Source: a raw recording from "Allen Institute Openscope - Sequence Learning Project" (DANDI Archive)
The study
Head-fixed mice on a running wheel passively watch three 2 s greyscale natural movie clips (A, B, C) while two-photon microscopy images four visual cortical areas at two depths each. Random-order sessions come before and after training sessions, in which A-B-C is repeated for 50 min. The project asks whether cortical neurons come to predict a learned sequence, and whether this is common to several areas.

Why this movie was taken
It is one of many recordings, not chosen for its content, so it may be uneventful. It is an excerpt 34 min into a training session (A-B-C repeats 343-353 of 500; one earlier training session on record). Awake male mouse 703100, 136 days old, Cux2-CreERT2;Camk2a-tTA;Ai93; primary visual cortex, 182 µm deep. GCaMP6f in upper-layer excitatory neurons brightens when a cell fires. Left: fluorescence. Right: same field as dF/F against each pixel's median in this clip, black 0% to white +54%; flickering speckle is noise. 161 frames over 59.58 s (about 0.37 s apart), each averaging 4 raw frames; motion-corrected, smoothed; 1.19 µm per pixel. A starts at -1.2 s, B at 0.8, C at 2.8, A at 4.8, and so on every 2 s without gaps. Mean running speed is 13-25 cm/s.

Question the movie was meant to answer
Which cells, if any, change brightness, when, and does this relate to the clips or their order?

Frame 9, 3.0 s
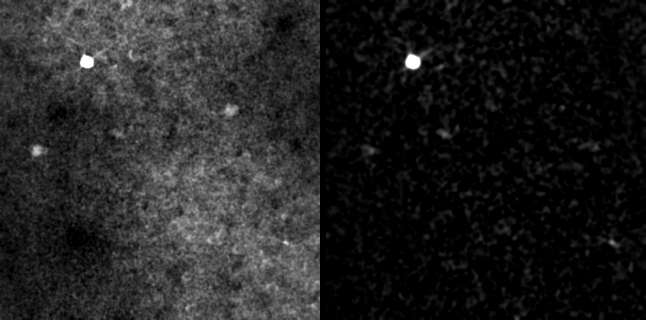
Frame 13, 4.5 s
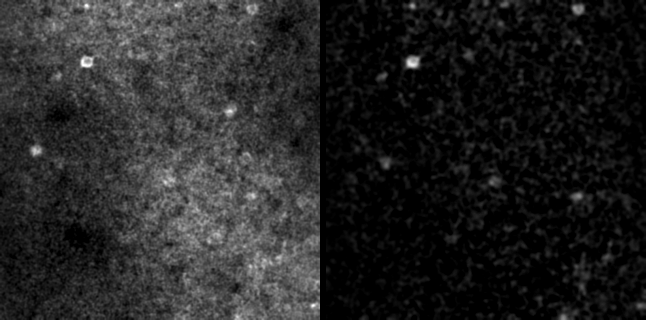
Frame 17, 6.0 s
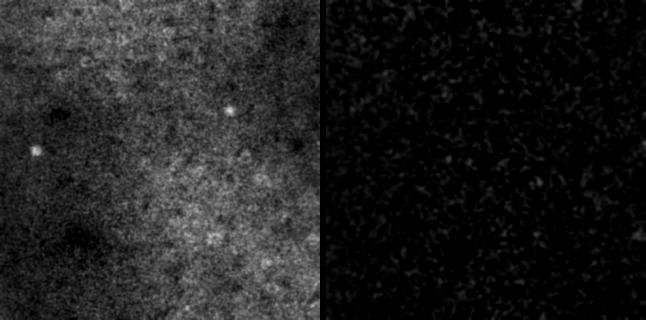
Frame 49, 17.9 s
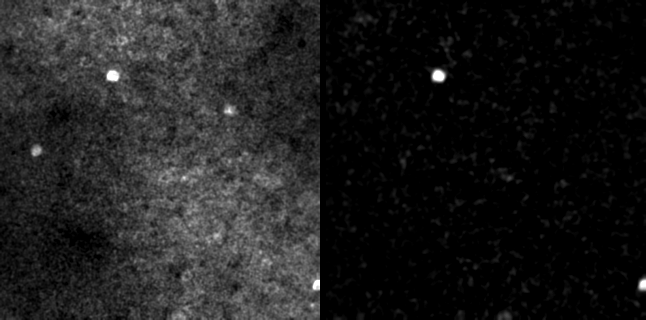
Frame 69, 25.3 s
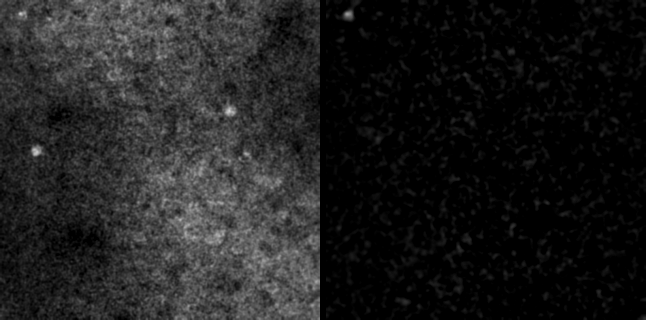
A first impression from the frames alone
The two responses of one neuron to clip C are scaled separately: the first varies greatly, the second stays modest. Seen: in the kymograph the near-C-onset response is weak on passes 2-5 and 8 but saturated on passes 1, 6, 7, 9 and 10. The response about 1.5 s later stays modest. On weak passes (around 9/10.4, 21/22.3 and 45/46.5 s) the two peaks are nearly equal; on strong passes the first far exceeds the second. Inference: one multiplicative gain on the whole cell should scale both peaks, and simple spike adaptation should make the second smallest after a large first. Neither fits well. The first event may sometimes switch into burst or dendritic-spike mode, or the two events may come from different inputs (for example feedforward drive and a predictive or feedback input), only one of which is modulated. The first peak is clipped, so the true ratio is unknown.

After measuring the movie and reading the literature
One neuron's two clip responses vary unequally
A mouse visual-cortex neuron fires twice around each showing of the same film clip; over ten showings its first response changes about tenfold and its second about fivefold, and the recording cannot tell whether the two are controlled separately.

The tests that would settle this, all 500 unclipped repeats and eye data, could not be run. What follows concerns one neuron of 46 detected, over ten passes.

An excitatory neuron in upper-layer V1 fires on each pass at the change from clip B to C and again about 1.5 s later. The first reader saw the first response vary greatly while the second stayed modest, and asked whether one gain could control both.

Both events come from the same soma, not from the neighbour, drift or repeated frames. The first peak is clipped on five of ten passes; fitting the footprint to unclipped pixels gives heights that read somewhat low. First peaks run from 12 to at least about 121%, second peaks from 9 to 48%. So the unequal range is seen, but the second is not constant. Averaging four raw frames could change a brief peak 1.5-1.7-fold: far less than the first peak's range, but as much as the second's difference between strong and weak passes.

Whether the two rise together depends on the readout. Raw peaks say yes (rho 0.81), as do the five weak passes (r=0.98). Removing the first event's decay leaves rho 0.70 or 0.37, unsaturated halo pixels give 0.12, and the five strong passes show no positive link.

A linear gain with imaging noise alone fails. With random spiking added, proportionality is rejected only if one spike gives about 5% dF/F, and not at 8% or more. That is a fair test for small linear spikes (power 0.85-0.96) but nearly blind if the indicator is supralinear (0.13-0.32). A shared gain is therefore allowed, not proven, and separate gains remain a serious rival. Bursts, dendritic spikes and predictive input are untested. Running and whole-field activity do not explain the strong passes; two of eight other cells covary, uncorrected.

In the same mouse before training, a matched but faint cell shows weak events at either time, and also outside C, so it neither confirms nor refutes the effect. The cell was not securely found in the later session; two neighbouring sites in another animal had negatively related events.

The kind is known. Xia et al. (PMC8397750) showed that different movie episodes of one mouse V1 neuron change rate in weakly related ways across weeks (mean correlation 0.13, 1,404 neurons). Only the within-minute time scale, in one cell, is left as new. The dataset record reports nothing on it.

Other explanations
(a) Separate gains for the two episodes. For: weak coupling after decay removal, halo rho 0.12, negative strong-pass correlation, negative rho at two sites in rec_16015152; PMC8397750. Against: raw rho 0.81, weak-pass r=0.98. About 45%, overlapping the best explanation.
(b) Burst or dendritic-spike switch. For: gap between first peaks of 27% and 65%. Against: 5 passes per group; supralinearity stretches large events; visible processes can be ordinary spike invasion. Untested; about 10%.
(c) Predictive or feedback drive of one event. Untested; weak candidate events exist before training. About 5%.
(d) Partial adaptation after a large first event. For: second flat across strong passes. Against: second is not smallest after the largest first. About 20%, can coexist.
(e) Eye, pupil or arousal. Running does not explain it (rho -0.15, -0.34). First peak covaries with 2 of 8 other cells (rho 0.73, 0.82, uncorrected), not with 6 of 8, nor whole field (-0.15). About 30% as contributor.
(f) Processing. Neighbour, drift and repeated frames excluded. Averaging four raw frames at shifting phase can change a brief peak 1.5-1.7-fold: too small for the tenfold first peak, but as large as the 1.7-fold strong/weak difference of the second. Phase does not correlate with first peak (rho -0.14) and only weakly with the ratio (0.42, p=0.23). Display clipping hides true height; smoothing and 8-bit depth do not create it. A 60 s excerpt from 500 repeats could by chance contain an unusual run.

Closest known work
Nearest: PMC8397750 (passages read; Xia et al. 2021): mouse V1 L2/3, repeated natural movies. Rates of different episodes in one neuron vary in different, not wholly independent patterns (mean correlation 0.13, against 0.46 for simulated i.i.d. Poisson, about 0 shuffled; 1,404 neurons); the episode is the unit of fluctuation. Same: two stable-time episodes with unequal gain. Left as new: only the time scale, ten passes within one minute, in one cell, with GCaMP6f; theirs is across weeks with GCaMP6s.
PMC4534383 (passages read; Lin et al. 2015): V1 variability as multiplicative gain plus additive offset, better than pure gain; not two episodes of one cell.
PMC8060029 (passages read): same mouse line with cell-attached spikes; detection 0.40 for 1 spike, 0.66 for 2 at high resolution, so few-spike readout is noisy.
PMC10849505 (passages read): V1 L2/3 sequence learning; no paired-episode gain in the passages read.
PMC509408 (abstract only): threshold amplifies input variability.

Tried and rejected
Neighbour, drift, duplicate frames: rejected. Running: no relation. Whole-field activity as shared gain: no relation. Frame-phase averaging: too small for the first peak, not excluded for the second's strong/weak difference. Footprint fit: usable, reads low; its first peaks agree with never-saturated halo pixels (rho 0.88), but the halo is too noisy for second peaks (quiet SD 20 raw units, many second peaks 6-60) and shows no coupling. Bimodality: not testable with 10 passes. Same cell in the later training session: not identified. Late-B or C-onset origin of the first event: unresolved, since some frames stamped 0.05-0.26 s before C are bright but each averages about 0.36 s and the stamp position is unknown.

